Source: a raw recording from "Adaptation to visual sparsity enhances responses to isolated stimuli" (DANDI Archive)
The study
The authors image genetically targeted neurons of the motion-vision pathways in the optic lobe of living, head-fixed Drosophila by two-photon microscopy while the fly views light and dark patterns. They ask how ON (brightening) and OFF (darkening) pathway neurons adapt to stimulus sparsity, that is, whether contrast changes are rare and isolated or dense.

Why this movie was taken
It is one of many recordings across cell types (including Tm1, Mi1 and T4/T5), not chosen for what it shows, and may be uneventful. Here Tm1 neurons, OFF-pathway medulla cells, express GCaMP6f (brighter = more calcium; split-GAL4 R41G07AD/R74G01DBD) in a female aged 2-7 days. Top: fluorescence. Bottom: difference from each pixel's median in this clip (grey none, white brighter, black dimmer). One optical plane; one minute starting 8.2 min into a 15 min recording; 195 frames, each averaging 4 raw frames, about 0.31 s apart at the stated 13 frames/s (the file also carries a conflicting rate of 3). Smoothed, background-subtracted, fixed contrast; no added motion or bleaching correction. Speckle is photon noise; paired black and white edges may be tissue motion; faint stripes may be stray stimulus light. Scale, orientation, and stimulus identity and times are not recorded.

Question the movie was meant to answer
Does calcium in Tm1 neurons change during visual stimulation, and if so where, when and in which direction?

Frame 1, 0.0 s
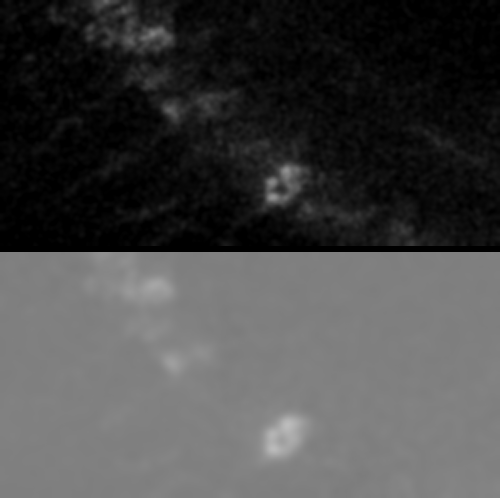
Tm1 neurons carry the OFF signal through the fly's optic lobe. From other work, there is one Tm1 per visual column. Its medulla arbor receives excitatory input, chiefly from the lamina neuron L2, and its axon ends in the first lobula layer (PMC6338461), where it releases acetylcholine onto the dendrites of T5, the OFF motion detectors. Darkening depolarizes Tm1, calcium enters through voltage-gated channels, and GCaMP6f brightens. Light should withdraw that drive, but Tm1 terminals showed no calcium response to bright bars (PMC8371135), so dips below rest are not expected to be large. The experiment asks whether the OFF response depends on how rare or crowded contrast changes are in the part of the scene each column views.

Calcium is already raised in a subset of columns as the clip opens. A lumpy, ring-like arbor stands well above its own median, and a cluster farther along the same band is raised more weakly, while the stretch between them stays near median. The band is probably one synaptic layer, with each patch the arbor of one or a few Tm1 cells; the faint threads beside it are probably neurites. The ring's knobs look more like boutons around a column than cytoplasm around a nucleus. Its uniformly positive difference, without a dark edge, argues against sideways motion and fits a local OFF response, though focus drift or later bleaching could contribute.

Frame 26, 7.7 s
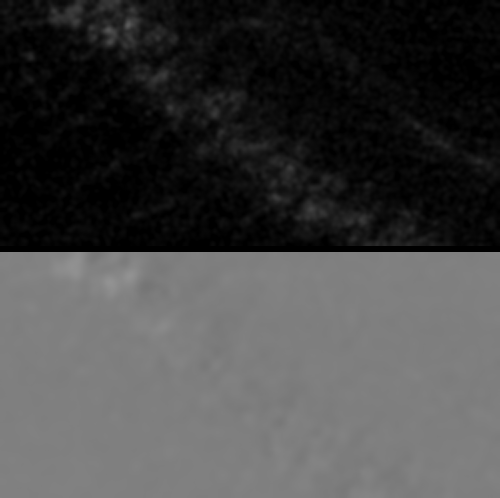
Neighbouring Tm1 columns raise and release their calcium at different times, so each is probably reporting darkening in its own part of the scene. The opening activity had not yet peaked: by 0.3 s the ring-like arbor about doubles its excess, while the cluster and part of the stretch between them brighten too. The ring then falls to about a quarter of that peak by 0.9 s and is near median by 1.5 s. The cluster clears by about 1.8 s but fires again at 2.5 and 3.1 s, when a diffuse rise also reaches the ring's part of the band. After a weaker rise at the cluster's end at 4.3 s, the whole band is quiet at 5.2 s. Such repeated, staggered episodes make bleaching or uniform focus drift, raised earlier, poor explanations for the ring's signal.

The ring's fall is quick enough for calcium pumps clearing the terminal once entry stops, with GCaMP6f's own unbinding adding some lag. Whether the drive ended because the OFF stimulus passed or because the response adapted cannot be told without stimulus times.

Arbors at the cluster's end respond weakly at 5.5 s and burst at 7.1 to 7.4 s, so the faint excess there at 7.7 s is the tail of that response. Fine light-dark mottling elsewhere probably reflects slight movement.

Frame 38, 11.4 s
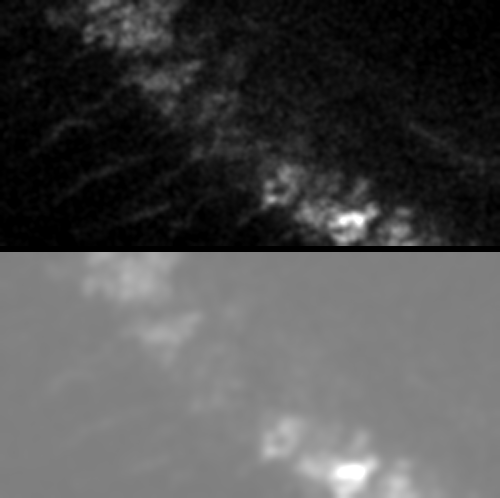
Tm1 columns now fire in separate episodes, with different groups of neighbours taking the lead each time, as expected if dark contrast lands on different parts of the retinotopic map. The cluster's end, still settling from its previous response at 8.0 s, fires a strong new burst at 8.3 s, ending abruptly against quiet neighbouring arbors, and is almost back to rest by 8.9 s. At 9.2 s the lead jumps to the ring-like arbor and the knobbly columns beside it, and at 9.5 s a weaker rise covers the cluster's end and the middle as that group falls. All fade by 10.8 s. The ring leads again at 11.1 s, and by 11.4 s that whole end lights up most strongly, while the cluster's end responds moderately and the middle barely.

The thread joined to the innermost active arbor at 8.3 s brightens with it, supporting the idea that these threads are Tm1 neurites, with calcium rising in the process as well as the arbor. The cluster's end reaches different heights in successive bursts, which could reflect different dark contrast or adaptation; stimulus times would be needed to decide.

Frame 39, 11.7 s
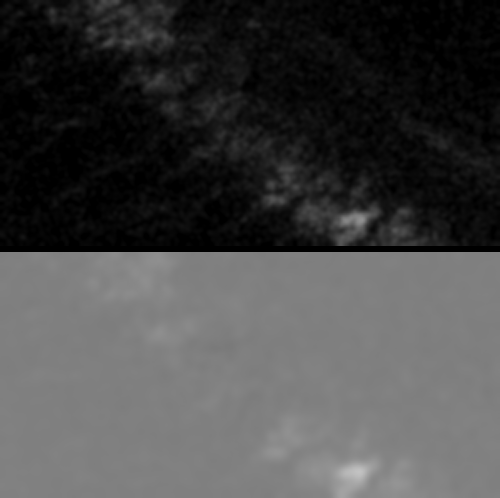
Tm1 columns at both ends of the band drop their calcium together, having probably lost their excitatory drive at about the same time. Within one 0.31 s frame, the ring-like arbor and the cluster's end lose most of their excess. The brightest arbor also falls steeply and keeps the largest remainder, but its peak was clipped, so its fractional loss cannot be compared. The neurites dim too.

This shared fall contrasts with the staggered ones earlier and fits a dark contrast ending across a wide part of the visual field, perhaps replaced by light. A fall this fast is close to what GCaMP6f can follow, so calcium entry probably stopped during or just before the previous frame; the remainder may be slow unbinding or incomplete clearance.

The weakly active middle also loses its small excess, so the fall reaches every active column. The arbors stay in place and none drops far below its usual level, arguing against sideways motion or a general loss of light, though a brief focus shift could contribute.

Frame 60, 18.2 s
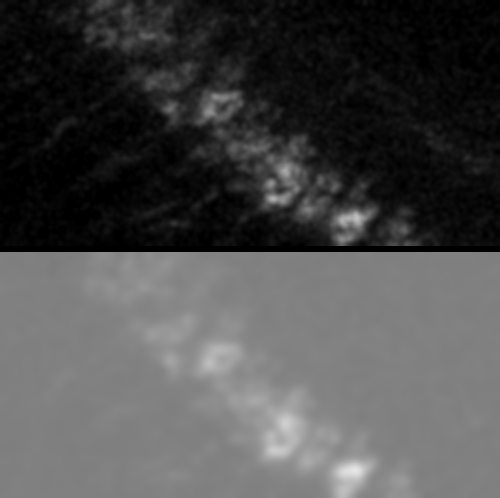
Tm1 columns keep being driven in changing combinations, and the middle stretch, mostly weak until now, joins in. At 12.9 s calcium rises from the cluster's end through the middle to the ring and the outermost arbor, and neurites meeting the middle arbors brighten with them. By 13.8 s the middle has fallen back while the ring's end strengthens. At 18.2 s a compact ring-like arbor in the middle stands out beside others. These cells therefore carry working GCaMP6f, and their earlier quiet probably reflects little OFF drive.

Adjacent columns also swap activity. The outermost arbor falls almost to rest at 14.5 s, then fires again at 14.8 s without the ring, and by 16.0 s the ring is bright while the outermost is weak. Movement or focus drift would hardly alternate like this between arbors that hold their places.

The ring recovers strongly after near-quiet at 14.8 and again at 17.5 s, so it shows no obvious lasting rundown. Faster adaptation remains untestable without stimulus times.

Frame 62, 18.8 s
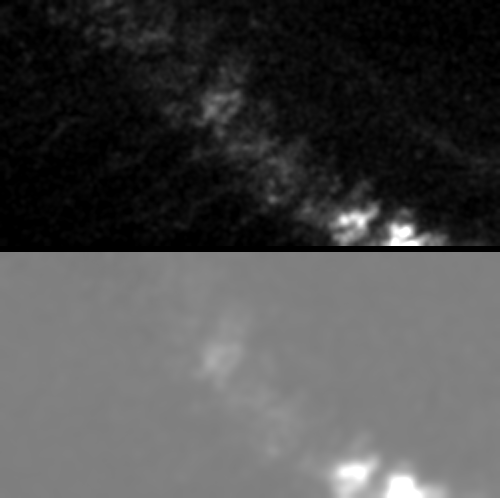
Tm1 drive is now concentrating at one end of the band. Calcium climbs in the last two arbors before the edge of the imaged field while their neighbours let theirs go. The outermost arbor is weak at 18.2 s, clearer at 18.5 s and intense by 18.8 s, with most of the gain in the final 0.31 s step. The arbor beside it was already active and rises less steeply. Over the same interval, the knobbly arbor a little further inward loses most of its excess, chiefly by 18.5 s, and the compact ring in the middle fades more gradually.

These opposite changes argue against focus drift and fit dark contrast arriving in some columns as it leaves others. The outward shift could be a moving dark edge or unrelated local changes; one transition cannot decide. In other work, Tm1 receptive fields have antagonistic surrounds, so strong darkening at this end might also help suppress nearby columns. The two brightest arbors reach the display ceiling, hiding their peak calcium.

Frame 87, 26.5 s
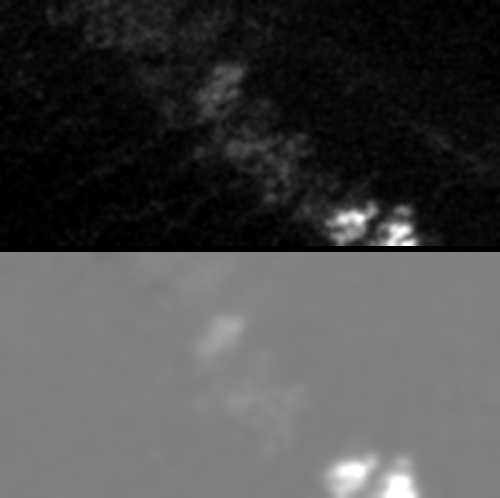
One Tm1 column now keeps its calcium raised by firing again and again, so its OFF drive is probably renewed often. The arbor next to the outermost one never returns to rest between 18.8 and 26.5 s, but its level swings widely: it peaks near 19.1 and 20.6 s, stays high from 22.2 to 24.6 s, and falls to about a third of its peak or less at 21.8 and 25.5 s before climbing again. The whole band was quiet at 5.2 s, so a permanently bright, unhealthy cell is unlikely. In other work Tm1 calcium decays during steady darkness, so these repeated rises fit repeated dark contrast better than one lasting step.

The outermost arbor follows many of the same swings, with peaks at 20.6, 23.1 to 23.4, 24.6 and 26.5 s, but sinks nearly to rest at 20.3 s while its neighbour does not. Further inward, a ring-like arbor flares at 19.1, 20.0 and 20.6 s and has faded by 21.2 s. Its flares beside an active column argue against obligatory lateral suppression, and its inward position weakens the simple outward-moving-edge idea. The middle's compact arbor nears median at 22.8 s, then regains calcium.

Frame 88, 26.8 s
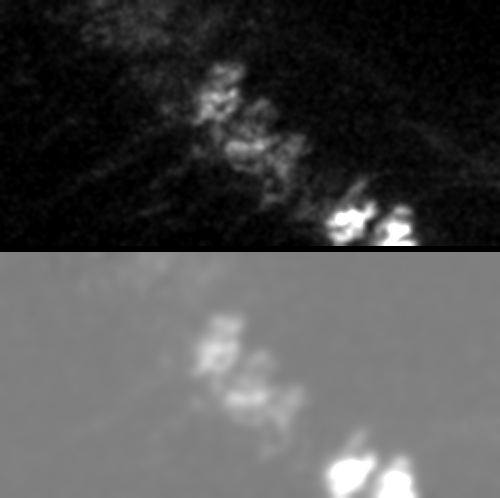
Tm1 columns from the middle of the band to its outer end gain calcium together, within one 0.31 s frame, so a common OFF drive probably reached them at nearly the same time. The compact arbor and its middle neighbours brighten clearly, while the two outer arbors climb further from an already high level. The cluster's end stays weak, so the drive does not reach every column equally. This is the rising counterpart of the shared fall at 11.7 s.

The long-active arbor's fresh gain favours renewed darkening over a response simply decaying through one long dark step, and shows it still had room to respond. Its peak is clipped, hiding the size of the gain.

A short process next to that arbor reappears, having been nearly invisible at 26.5 s. It also brightened at 11.4, 20.6 and 23.7 s with the arbor, but at 9.2 s with the knobbly columns while this arbor was barely active, so it may belong partly to a neighbour. The compact arbor gains most in its ring-like part, so a slight focus shift could contribute, but probably not explain brightening across so many separate arbors.

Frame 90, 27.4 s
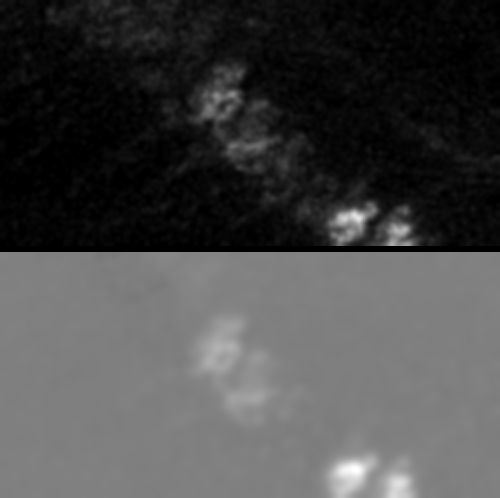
Tm1 columns that had risen together now let their calcium fall, so the shared OFF drive was probably brief, though adaptation of the response would look similar. The decline is not quite synchronous. The arbors on the outer side of the middle stretch fade first, clearly by 27.1 s, while the compact ring-like arbor still holds its level. By 27.4 s the compact arbor and its neighbours have dimmed too, and the two outer arbors drop below the display ceiling but stay well above median.

That stagger suggests excitation ended at slightly different times in different columns, and it argues against a single loss of focus or light. The later, broader drop alone could include a small focus change, although the arbors keep their places and outlines.

The process beside the long-active arbor fades with it and is barely visible by 27.4 s. This fits calcium leaving the process as depolarization ends, but its faint signal would also be the first to be lost in a small focus change.

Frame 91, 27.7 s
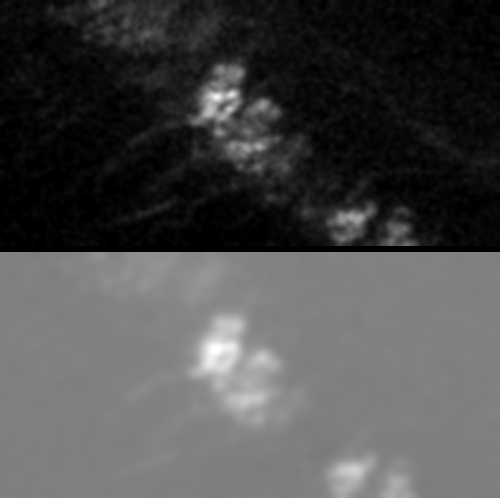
Tm1 columns in the middle of the band are driven again while the two outermost columns keep losing calcium, so dark contrast has probably returned to one part of the visual field as it leaves another. Within one 0.31 s frame, the compact arbor climbs to the strongest signal in the band. Its middle neighbours rise less, and the cluster's end gains faintly. The long-active arbor and the outermost one dim further, still above median.

The middle's earlier fall was therefore a short gap between excitations, not the end of its activity, and any adaptation left room for a strong response almost at once.

Neurites beside the middle arbors brighten too, including one meeting the compact arbor, probably because calcium enters these processes during strong depolarization. The knobs look crisper, so slightly better focus may add to the gain, but a uniform focus change would not explain the simultaneous outer decline.

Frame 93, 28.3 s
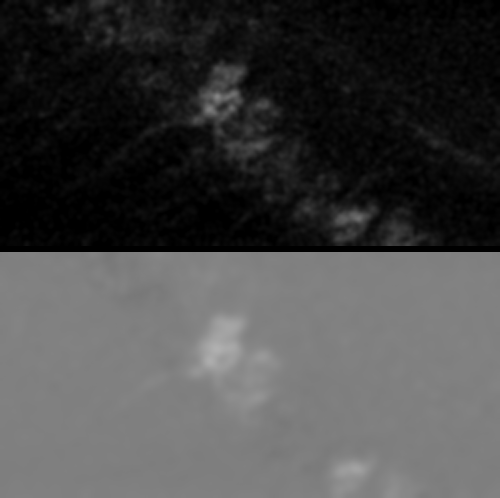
Tm1 columns along the band are now losing calcium together, so the renewed drive to the middle was short, or its response adapted quickly. The decline has two phases. By 28.0 s the compact arbor has dipped only slightly, while the two outer arbors have dimmed more clearly. By 28.3 s the compact arbor has lost more than half of its excess too, its neighbours are only weakly raised, and the outermost arbor is near median. The long-active arbor keeps a modest remainder.

The cluster's end goes from faintly raised to median, with small patches just below it. These are more likely resting level or slight movement than inhibition by light, because Tm1 terminals in other work gave no calcium response to bright bars (PMC8371135).

The neurite meeting the compact arbor stays visible as that arbor dims, keeping about half of its signal, while other neurites fade. Its calcium probably follows the arbor it joins, which is still the most active one in the band, although a small focus shift could also favour it.

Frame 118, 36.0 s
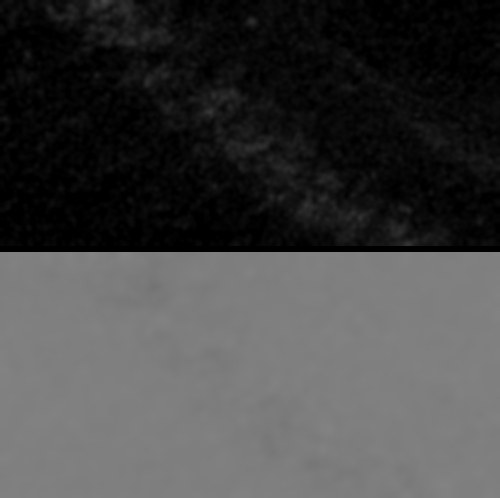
Most Tm1 columns fall back to resting calcium, while the cluster's end still fires in isolation, so OFF drive has probably become rare across the imaged part of the visual field rather than stopping. The compact arbor declines gradually and is near rest by 30.5 s, and the long-active one fades with it. At 30.2 s the arbors at the tip of the cluster's end rise weakly. At 33.8 s they burst strongly, about as high as in earlier episodes, then fall most of the way by 34.2 s and rest by 34.5 s. A very faint rise passes through the outer arbors near 32.3 s; its haziness leaves slight focus change possible. The middle and the ring's end give no clear response.

So local a burst during a general lull fits sparse dark contrast falling on one small part of the scene. Adaptation alone fits the lull less well, because columns with very different recent activity are quiet together.

The arbors keep their dim outlines in place, probably from resting GCaMP6f fluorescence, arguing against loss of focus. The long-active arbor's return to rest supports repeated visual drive over an unhealthy cell. Slightly sub-median patches may be resting level, since the median includes active periods, rather than inhibition.

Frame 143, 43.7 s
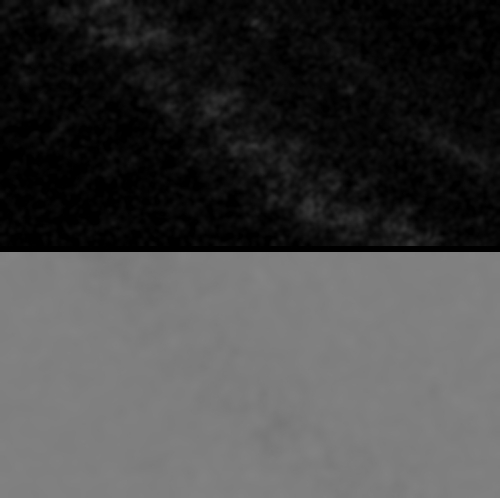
Tm1 columns rest most of the time, with one brief response at 37.5 s showing that the band is not silent. Calcium then rises moderately in the inner part of the cluster and in the compact arbor of the middle, with the neurites beside them, and is mostly gone by 37.8 s. The tip of the cluster's end gives faint flickers at 36.3 and 40.3 s. The ring's end and the long-active arbor show no clear response, and from 41.8 to 43.7 s no arbor rises clearly above its median.

The 37.5 s event recruits different columns from the burst at 33.8 s, and both last only one or two frames. Such rare, local episodes fit sparse dark contrast reaching one part of the visual field at a time, though spontaneous events cannot be excluded without stimulus times. Columns that stay quiet may simply see an unchanging part of the scene.

The arbors keep their faint outlines, so the imaging plane still contains them and resting GCaMP6f remains detectable. The faint sub-median patches stay largely on the band and do not deepen steadily, which supports resting level over active inhibition and shows no obvious bleaching.

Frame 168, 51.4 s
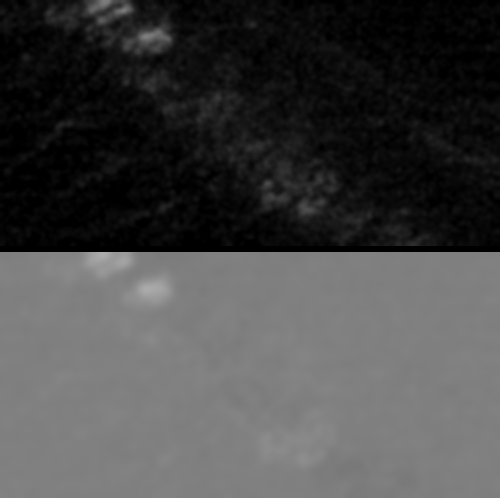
Tm1 columns at the cluster's end respond in separate bursts that become more frequent, so dark contrast has probably begun to return more often to their part of the visual field. After rest at 43.7 s, their calcium starts to rise at 45.5 s, peaks across the whole end at 45.8 s, and is nearly gone by 46.5 s. At 49.5 s only the outer part of that end bursts, falling again by 49.8 s. From 50.5 to 51.4 s two arbors there stay well above median, separated by a quieter gap. A knobbly, ring-like group toward the other end shows its first faint rise at 51.4 s, and the middle stays near median.

The bursts recruit different subsets of the same end, and strong and silent columns lie side by side, which fits local dark contrast rather than uniform dimming. Responses this clear argue against bleaching, loss of the cells from the plane or lasting rundown. Their peaks are similar to or lower than those of the busy opening seconds, so the quiet brought no obvious enhancement, although the stimuli may differ.

Neurites beside the band brighten at 49.5 s, including some meeting arbors that stay at rest, so slight focus change may add to any calcium rise in them.

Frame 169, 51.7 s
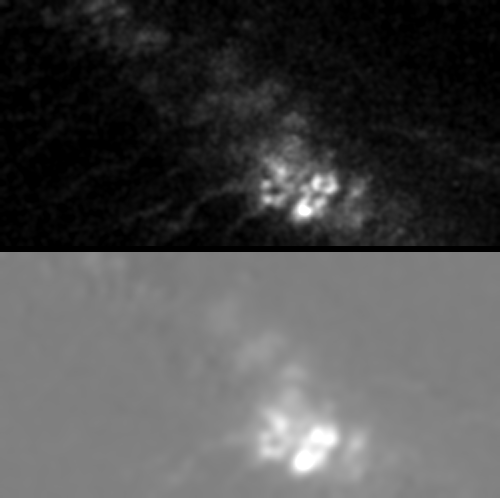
Tm1 columns toward one end of the band burst into strong activity while the two arbors that led at 51.4 s let their calcium go, so OFF drive has probably moved to a different part of the visual field. Within one 0.31 s frame, the knobbly, ring-like group goes from weakly raised to the display ceiling, suggesting its faint signal was the start of this response. An arbor just beyond it rises moderately and the middle only slightly, while the opposite end falls nearly to median.

These opposite changes argue against a general focus shift, though a small one could sharpen the knobs. A single dark edge sweeping along the band fits poorly, because both ends were already active together while the middle stayed near median.

Neurites running toward the active group now rise faintly in the difference signal, so calcium probably increases in them too. The strong response after the long quiet shows these cells remain fully excitable, but clipping hides its peak, so any enhancement by rest cannot be judged.

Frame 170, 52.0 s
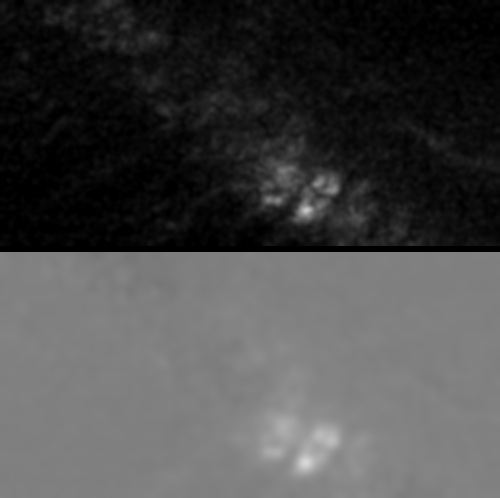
Tm1 columns in the strongly active group are already losing calcium, so the OFF drive behind this burst was probably brief. Within one 0.31 s frame the knobbly, ring-like arbors fall from the display ceiling to a clear but moderate excess. The arbor just beyond them and the middle stretch drop nearly to median, and the opposite end finishes its own decline. The group's remainder probably reflects its higher peak, with calcium still being cleared and GCaMP6f still unbinding. Fast adaptation, or brightening that closes calcium channels, would look similar at this sampling rate.

The neurites running toward the group lose their faint rise as the arbors dim, which fits calcium entering them only during strong depolarization.

The arbors stay in place, but some knobs blur or fade more than others, and a thread on the band's other side becomes clearer with little positive difference. A small focus shift may therefore exaggerate the fall, though it is unlikely to explain so large a loss across separate arbors.

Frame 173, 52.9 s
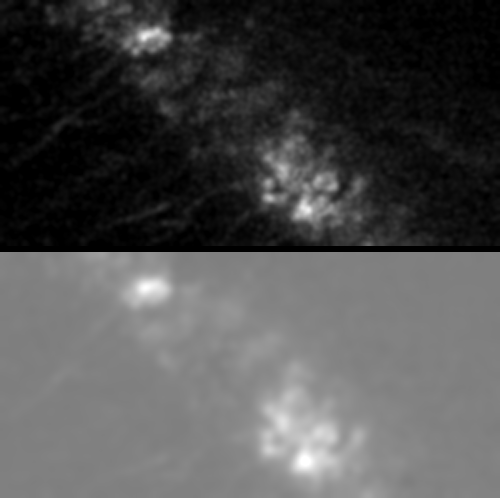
Tm1 columns at the two ends of the band are driven again, one after the other, so dark contrast probably reached separate parts of the visual field about one frame apart. The knobbly group nearly finishes its decline by 52.3 s and stays near median at 52.6 s, while an arbor at the opposite end rises strongly and its neighbour nearer the edge of the field rises less. By 52.9 s that arbor has climbed further and its neighbour has faded. The knobbly group has surged back within one 0.31 s step, now with its inward neighbours and the arbor just beyond. The middle rises only weakly.

The knobbly group's second peak, about 1.2 s after the first, reaches roughly two thirds to four fifths of its height, and clipping of the first can only hide a larger difference. Quick adaptation after a long rest could do this, but so could weaker or differently placed dark contrast, or a peak falling between frames. The broader recruitment suggests a larger or differently placed dark region.

Neurites near the active end brighten at 52.6 s, probably with calcium, but a kinked one then fades as a straighter one appears, so slight focus change or movement may contribute.

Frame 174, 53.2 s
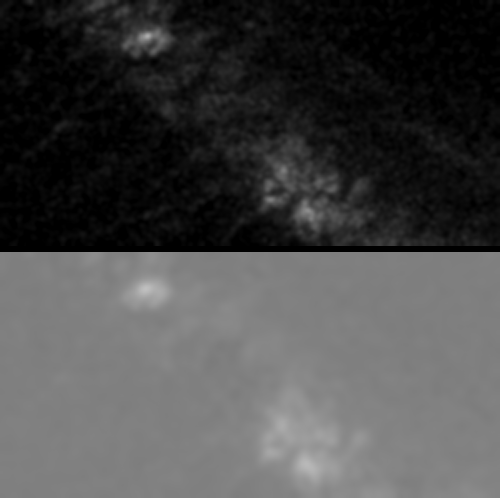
Tm1 columns at both ends of the band lose calcium together, so the OFF drive that reached them about one frame apart has probably ended, or been cut off by brightening, at nearly the same time. Within one 0.31 s frame, the knobbly group and the arbor at the opposite end both fall by about half or more, and the weakly raised middle drops nearly to median. The remainder in the active arbors is probably calcium still being cleared and GCaMP6f still unbinding. As after the first burst, the group's response peaks for only about a frame.

The straighter neurites near the group fade with it, as expected if their calcium depends on strong depolarization. Knobs in the group change shape and the outlying arbor becomes hazier, so a small focus shift may exaggerate the decline. The thread on the band's other side keeps the same contrast, however, which argues against a large shift, unlike at 52.0 s when it sharpened.

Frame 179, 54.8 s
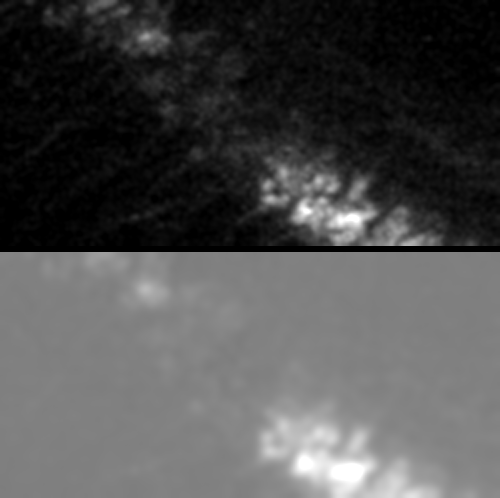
Tm1 columns toward one end of the band clear most of their calcium and are then driven a third time in about 3 s, now over a wider stretch, so dark contrast probably covers more of the visual field they view. Both ends are nearly at median by 53.5 s and still at 53.8 s. The knobbly group rises faintly at 54.2 s and clearly at 54.5 s, then reaches the display ceiling in its outer part by 54.8 s as the columns beyond it, out to the edge of the field, join. The opposite end rises moderately at 54.5 s but then changes little, and the middle stays weak.

This outward recruitment could be a spreading or moving dark region, or separate local darkenings. The build-up over about three frames is slower than the burst at 51.7 s, perhaps because the drive grew in steps. The group's outer arbors respond nearly as strongly as in the first burst, but its inner arbors reach only about two thirds to three quarters of that peak, so the centre of the drive may have moved outward, or those columns may have adapted.

Fine neurites near the group reappear with little positive difference, and the knobs sharpen, so slightly better focus may contribute, but not explain so uneven a rise.

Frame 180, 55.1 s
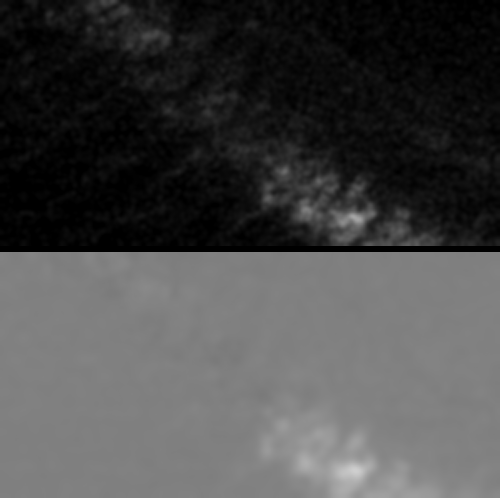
Tm1 columns along the whole band lose calcium together, so the third OFF drive has probably ended, or been cut off by brightening, across both responding parts of the visual field. Within one 0.31 s frame, the knobbly group falls from the display ceiling to a moderate excess, the columns toward the edge of the field keep only a weak one, and the opposite end drops nearly to median.

These columns joined at different times over the previous three frames yet fall in the same step. That favours a shared end of excitation over each column adapting on its own schedule, though fast adaptation is not excluded. The brightest arbor keeps the largest remainder, as expected if calcium clearance and GCaMP6f unbinding start from a higher peak.

The arbors hold their places, but their knobs look hazier and the fine neurites fade, so a small focus shift may again exaggerate the fall.

